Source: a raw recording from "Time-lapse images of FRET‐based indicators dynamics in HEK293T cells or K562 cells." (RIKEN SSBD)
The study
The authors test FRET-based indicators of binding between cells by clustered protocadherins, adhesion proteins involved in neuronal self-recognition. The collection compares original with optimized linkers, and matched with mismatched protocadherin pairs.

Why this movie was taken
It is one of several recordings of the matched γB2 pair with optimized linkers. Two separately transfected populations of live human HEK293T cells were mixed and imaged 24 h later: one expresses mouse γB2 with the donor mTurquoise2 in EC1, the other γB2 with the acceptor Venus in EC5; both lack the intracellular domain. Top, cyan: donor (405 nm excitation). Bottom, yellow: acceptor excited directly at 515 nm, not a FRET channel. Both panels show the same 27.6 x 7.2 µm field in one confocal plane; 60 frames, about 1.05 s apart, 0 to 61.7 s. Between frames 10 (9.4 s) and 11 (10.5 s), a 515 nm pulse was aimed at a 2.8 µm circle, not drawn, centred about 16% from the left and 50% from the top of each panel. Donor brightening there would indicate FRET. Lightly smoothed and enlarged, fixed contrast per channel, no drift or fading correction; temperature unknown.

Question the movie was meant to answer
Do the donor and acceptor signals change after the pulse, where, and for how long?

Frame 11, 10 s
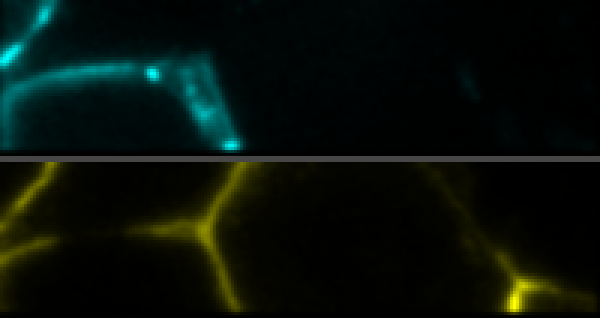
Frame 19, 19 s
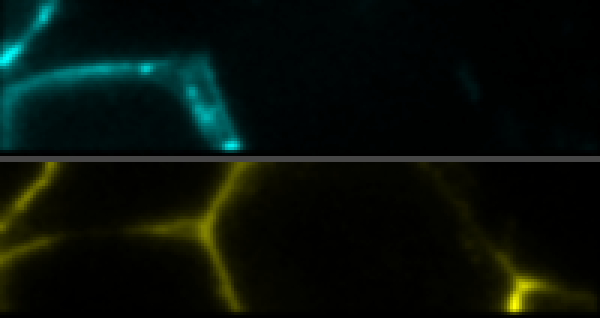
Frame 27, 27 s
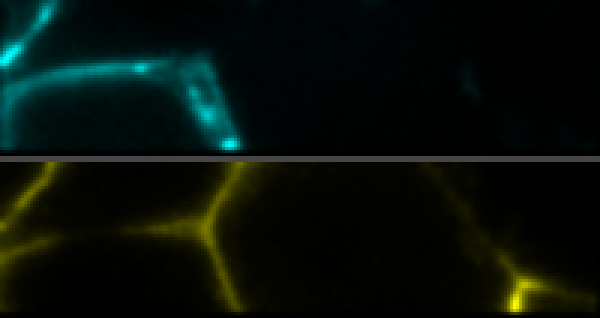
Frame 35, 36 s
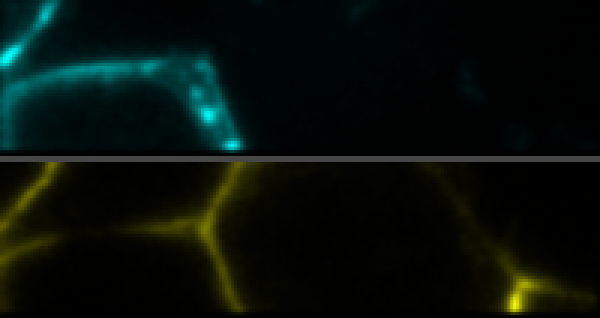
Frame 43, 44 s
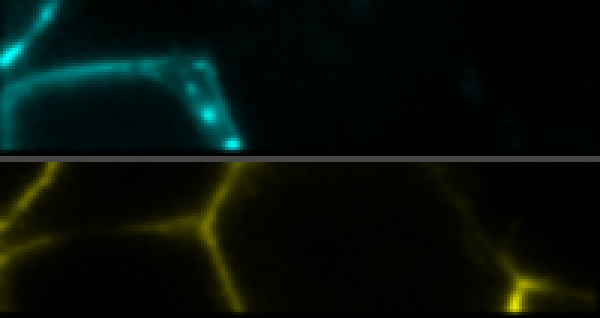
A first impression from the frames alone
Venus-tagged γB2 hardly refills a 3 µm gap in 51 s, although it lacks its intracellular domain. The gap keeps nearly the same length, with a faint trace inside and little blurring of its edges. A freely diffusing membrane protein would probably have refilled much of it. The restraint therefore does not need the intracellular domain, and a trans/cis array is a likely cause; crowding or an immobile membrane environment could also act. One caution is that Venus beside the gap loses about half its light, so a trace that stays constant in raw brightness would in fact be growing relative to its neighbours. Slow exchange could be hidden there.

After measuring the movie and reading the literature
Protocadherin at cell contacts barely moves sideways
When a roughly 3 µm stretch of a fluorescent protocadherin was bleached at a contact between two cells, the dark gap stayed almost empty for 50 seconds in all six movies examined, so the protein hardly slides along these contacts even though its inner tail has been removed; why it is held is untested.

What holds the protein was not tested. No mismatched pair, binding mutant, full-length protein, contact-free bleach or weaker pulse was available, so the cause below is inference.

The movie was made to measure FRET, but its Venus pulse also works as FRAP. In the main movie the gap core drops to about 9% and is 8% at the end. Corrected by remote contacts it goes from 11% to 13%, and the gap stays 3.3-3.7 µm wide. The first reader's caution was right: Venus beside the gap fades faster, to 56%. Against that flank the core rises from 12% to 16% with no broader edge.

Six of six movies, with both linker sets, keep the gap. Fits to nine usable edges give diffusion below 0.002 µm²/s, and the same fit recovers injected values of 0.003-0.03 within about 20%. The core/flank ratio alone is less strict: eight of nine edges lie below 0.01, and one, in a sliding original-linker contact, implies 0.0185. Some edges broaden, so exchange is slow rather than absent. A single plane, full time courses and gap cores above the black level make projection, excerpting or clipping unlikely causes; saturation could slightly hide filling in two movies.

For this construct, the deleted intracellular residues are therefore not needed for the slow refilling. The Methods confirm the deletion. The claim covers γB2ΔICD at donor-facing HEK293T contacts over about 50 s, not native protocadherins.

My preferred cause, at 45%, is a cis-plus-trans array. Trans pairing alone can leave proteins mobile: LI-cadherin diffuses at 0.12 µm²/s in HEK293 contacts, and tailless E-cadherin recovers like a non-binding mutant. The nearest paper, PMC11830823, shows an ordered zigzag for γB4 without its intracellular domain but not for full-length γB4. The deletion may thus itself create the immobility. Slow trans unbinding, crowding and light damage remain open. The only candidate contact-free signals conflict: a haze in one movie partly refilled, while dim off-contact pixels in others stayed mostly flat, and neither is certainly plasma membrane.

The source paper plots Venus in the bleached spot over time, by its Fig. 2d caption, so a flat trace is probably in print, but it uses the pulse only for FRET efficiency. I found no FRAP of a clustered protocadherin in a limited open search. What is left as new is a modest mobility bound for γB2 without its intracellular domain; the decisive test is the same bleach in cis and trans mutants.

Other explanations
1. Trans binding alone with slow unbinding, no cis array (about 25%). For: FRET. Against: LI-cadherin trans contacts in HEK293 give D = 0.12 µm²/s. Not excluded; needs a cis mutant.
2. Crowding, membrane fences or limited supply in a narrow contact (about 20%). For: a non-binding E-cadherin mutant is still about 31% immobile in junctions; off-contact bleached pixels here are mostly flat. Against: 31% is far from nearly all. Needs a trans mutant or contact-free bleach.
3. Cross-linking or damage by the full-power pulse (about 8%). Not excluded; needs a weaker pulse.
4. Fading, motion or display hides a real refill (about 2%). Against: flank normalisation, edge fits with free shift and injected-D controls.
Residual trace: donor bleed-through is unlikely to explain all of it; Venus at bright donor blobs in Post 190220_07 is 3-5 levels versus about 15 in its core. The rise of about 2% from frame 11 to 12 may be photoswitching or a small mobile pool.

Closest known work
Nearest: PMC11830823 (passages opened). Same: clustered protocadherin, HEK293 contacts, intracellular domain removed. It shows an ordered zigzag for γB4-ΔIC and none for full length. Differs: fixed-sample electron tomography, γB4 not γB2, no FRAP passage found. Left as new here: a mobility bound for γB2ΔICD in living contacts.
PMC3478510 (passages opened): FRAP of LI-cadherin at HEK293 contacts, D = 0.12 µm²/s, full redistribution in minutes; opposite. It also cites E-cadherin as up to 90% immobile in mature plaques, assumed cytoskeletal.
PMC4728362 (passages opened): tailless E-cadherin recovers like a non-binding mutant; opposite.
PMC8901172 (passages opened): cis/trans lattice model and binding; no mobility.
PMC8593154 (source, opened): same movies, mobility not discussed.
PMC4660814, PMC10544333, PMC12157453 (opened): protocadherin trafficking, no FRAP found. PMC9407605 could not be opened.

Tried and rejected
FWHM alone: too coarse for small D. Left edge of the main movie: background contaminated. Two-component fits: unstable. Haze in Post 190222_07 and off-ridge bleached pixels as contact-free controls: uncertain compartment and conflicting results. Image processing: single confocal plane, so no projection; profiles sum 9 rows and average 4-10 frames, and the 0.11 µm smoothing is small beside 0.7-1 µm edges. Averaging cannot empty a gap that is also seen in single frames. All 60 frames were used in the time courses, so excerpting is not the cause. Display limits: black is clipped (13% zeros in the interior), but gap cores lie above it (7-19 levels versus 0-1). Flank pixels saturate in Post 190220_01 (19 of 66 columns) and Pre 190220_04 (12 of 44), which could slightly hide filling there; the main, Post 190220_07 and Pre 190214_05 profiles have none, Post 190222_07 3 of 122. Ten literature searches, limited to titles and abstracts of open papers, found no FRAP of a clustered protocadherin at contacts.

